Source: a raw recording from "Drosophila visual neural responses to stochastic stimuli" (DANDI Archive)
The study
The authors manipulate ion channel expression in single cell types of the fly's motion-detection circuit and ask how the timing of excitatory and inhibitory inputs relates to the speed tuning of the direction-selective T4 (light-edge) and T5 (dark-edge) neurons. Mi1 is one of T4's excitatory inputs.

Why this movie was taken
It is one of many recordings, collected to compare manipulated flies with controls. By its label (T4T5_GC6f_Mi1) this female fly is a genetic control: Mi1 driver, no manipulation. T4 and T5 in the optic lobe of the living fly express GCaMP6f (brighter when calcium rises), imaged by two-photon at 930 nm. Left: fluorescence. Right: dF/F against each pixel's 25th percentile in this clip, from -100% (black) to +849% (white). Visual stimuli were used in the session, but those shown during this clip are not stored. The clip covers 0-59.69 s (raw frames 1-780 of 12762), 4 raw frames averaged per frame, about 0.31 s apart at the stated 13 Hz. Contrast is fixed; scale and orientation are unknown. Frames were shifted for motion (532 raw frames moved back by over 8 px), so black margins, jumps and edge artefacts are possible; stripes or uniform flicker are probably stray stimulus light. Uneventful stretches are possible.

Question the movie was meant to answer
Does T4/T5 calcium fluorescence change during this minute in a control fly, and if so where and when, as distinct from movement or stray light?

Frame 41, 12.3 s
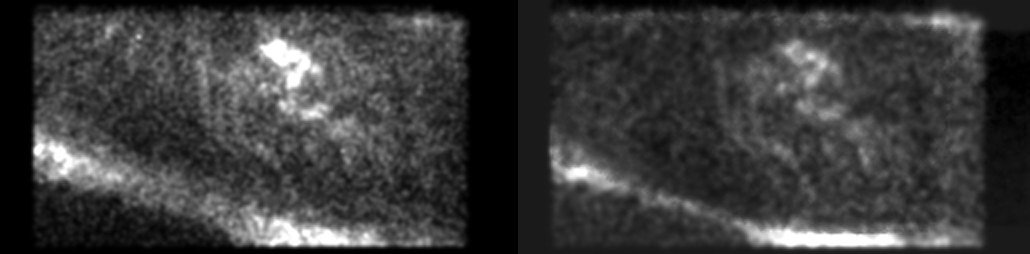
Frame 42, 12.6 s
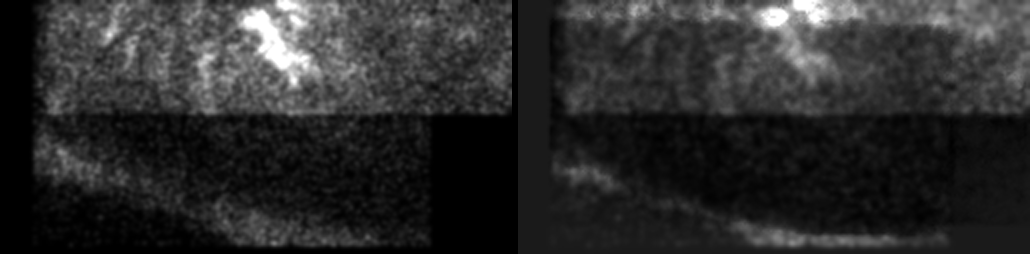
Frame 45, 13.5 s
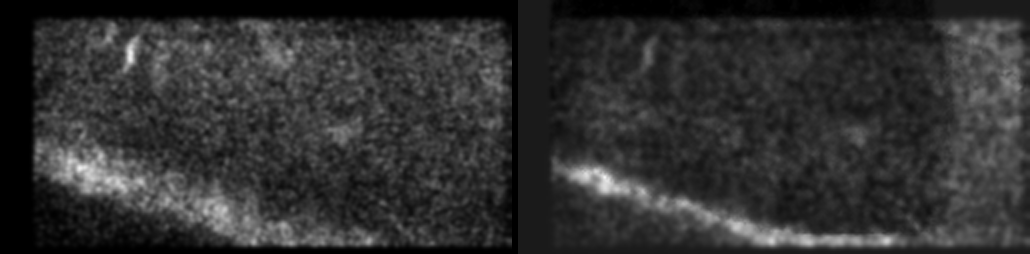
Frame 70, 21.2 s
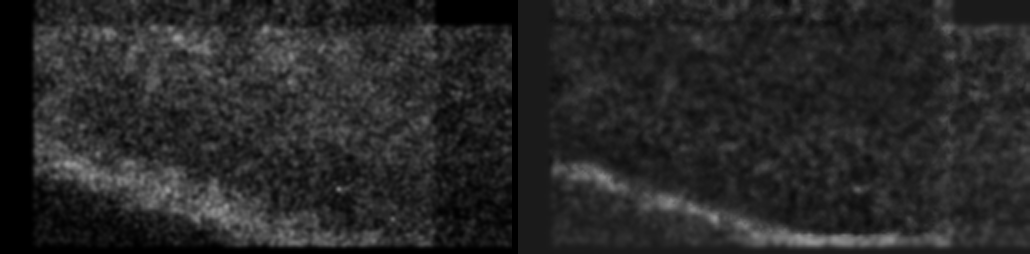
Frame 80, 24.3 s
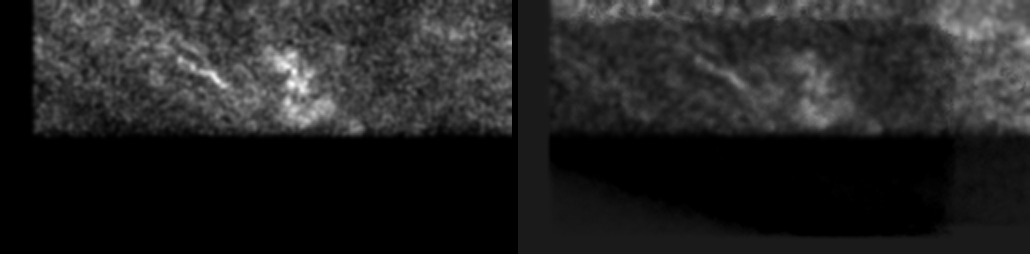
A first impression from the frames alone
Inward and outward waves seem to use two parallel tracks, not one curve: possibly two adjacent lobula plate layers with opposite direction preference. Seen: my notes said both directions follow the same curve. Comparing the sheets with the band as reference, the inward waves (1, 2, 5) run closer to the band, and the outward waves (3, 4) run on a line set off by roughly a cluster width, away from the band. The lasting tissue shift near 31.4 s does not easily explain this: wave 5 comes after it, with the band placed much as at 46.2 s, and still uses the inner track. Known: T4/T5 subtypes with opposite preferred directions end in adjacent lobula plate layers. Inference: the offset may show two opposed subtypes separated in one plane, so each group answers one direction only. Offsets were judged by eye.

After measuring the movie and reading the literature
Opposite motion waves use neighbouring strips of tissue
In the fly's motion-detecting neurons, activity sweeping one way and activity sweeping back peaked in two neighbouring strips of tissue in this fly and, for one pair of sweeps each, in four other flies, which fits the known layering of these cells by preferred direction, although the layers and the stimulus were not identified.

T4 and T5 cells report local motion, and each of their four subtypes sends its axons to its own lobula plate layer; layer 1 carries front-to-back and layer 2 back-to-front motion. Opposite edges should therefore send patches of calcium sliding in opposite directions along adjacent layers. The first reader suspected this by eye.

What remains untested comes first. No stimulus log or anatomical marker exists, so tuning and layer identity are inferred. The second pair of sweeps does not clearly repeat the offset (median +4 px in the one fly with enough rows). The reader's claim that each group answers one direction only is not supported: 26-75% of outward-sweep pixels are also active in the inward sweep.

The offset itself is there. Measured from the marginal band in each usable frame, 5 of 5 waves in the main clip, each held out in turn, fall nearer their own direction's track. Inward clusters lie 113-142 px from the band edge and outward ones 146-196 px at matched positions, in the enlarged picture. One inward point at the upper end strays by 28 px from a straight line. The tracks converge, so they are neighbours and not parallel.

Frame shifting could have produced a false offset, and there are real steps and mixed frames. It does not explain this one: wave 4 (frame 151) and wave 5 share a registration and peak at rows 60 and 107 at x=360. Averaging four raw frames smears a wave along its path rather than across it. Depth movement linked to the stimulus could not be measured.

In other flies, sweeps come at shared clip times, so a stimulus drives them. For the first inward and outward sweeps, 4 of 4 testable flies show the offset on the same side, by a median 44-56 px, in every row bin. Two of them moved by at most 4 px during the events; one moved more, and one could not be measured during the inward event. Event maps for this pair are negatively correlated (-0.10 to -0.19), while the two inward events correlate at +0.30 to +0.35 in three of four flies. A fifth movie was not testable.

Opponent subtypes in adjacent layers remain the best explanation, at about 75%. Lobula dendrites or different edge types remain possible, the more so because one fly has a second inward stratum.

None of this is new. The nearest paper opened imaged the same terminals with the same indicator and moving edges, and found layers A and B tuned to opposite horizontal directions; gratings had shown direction-specific sublayers earlier. The source paper could not be opened, so whether it shows the tracks is unknown.

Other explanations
1. Registration, projection or excerpting: about 5%. Could processing produce it? The frame shifts (532 raw frames moved back) could create false offsets, and mixed frames do. Averaging 4 raw frames smears a wave along its path and, with indicator lag, displaces it backwards along that path, not sideways off it (inference). Against: waves 4 and 5 at one registration; motion of at most 4 px in two other flies against offsets of 49 and 56 px. Depth movement tied to stimulus direction was not measurable. A one-minute excerpt cannot show long-term stability.
2. Two neuropils (lobula T5 dendrites against lobula plate axons), or ON against OFF edges, or different edges in the two event pairs: about 17%. For: a second inward stratum in 3382 (peaks x=210 and 285 around the outward peak at 255); the second event pair lacks the clear offset. Against: dendrites of opposed subtypes share a layer (established knowledge), so a change of neuropil would not by itself reverse the sweep.
3. One track sampled at different positions: about 2%. Against: 5/5 held-out waves at matched along-track position.
4. Stray light or plain movement brightening: below 1%. Against: local travelling clusters at shared times.

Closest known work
Nearest: PMC8769539 (opened, passages): GCaMP6f in T4/T5 axon terminals, ON/OFF moving edges, layers A and B tuned on average to opposite horizontal directions, retinotopic tuning maps. Same cells, indicator and layering; differs in having a known stimulus, 14 flies and per-cell tuning. 
PMC5582866 (opened, passages): states layer 1 front-to-back, 2 back-to-front, 3 upward, 4 downward, citing Maisak et al. 2013, which I did not open. 
PMC5047565 (opened, passages): gratings in four directions activate specific lobula plate sublayers. 
PMC13211874 (opened, passages): T4/T5 pixels routinely assigned to layers A-D. 
PMC10522332 (opened, passages): similar imaging set-up; the passages read do not map layers.
Left as new: nothing biological; only that the layering can be seen in these unlabelled clips.

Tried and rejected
- Tissue step at 31 s as cause: rejected.
- Strictly parallel tracks: rejected.
- Each group answering one direction only: not supported (26-75% of outward pixels also active in the inward sweep).
- Clean repeat by the second event pair: not found.
- Outward timing gradient in 3117: r +0.71 in the first window but +0.17 in a taller one; its outward window was also cut at f113 because a second, later burst follows.
- 'Drift below 1 px' in my first draft came from quiet segments, not event frames; replaced by a check.
- Wave frames without a band, or mixed, not used for the claim; right-hand panel not used because its baseline is distorted by shifts; rec_15982469 dropped.

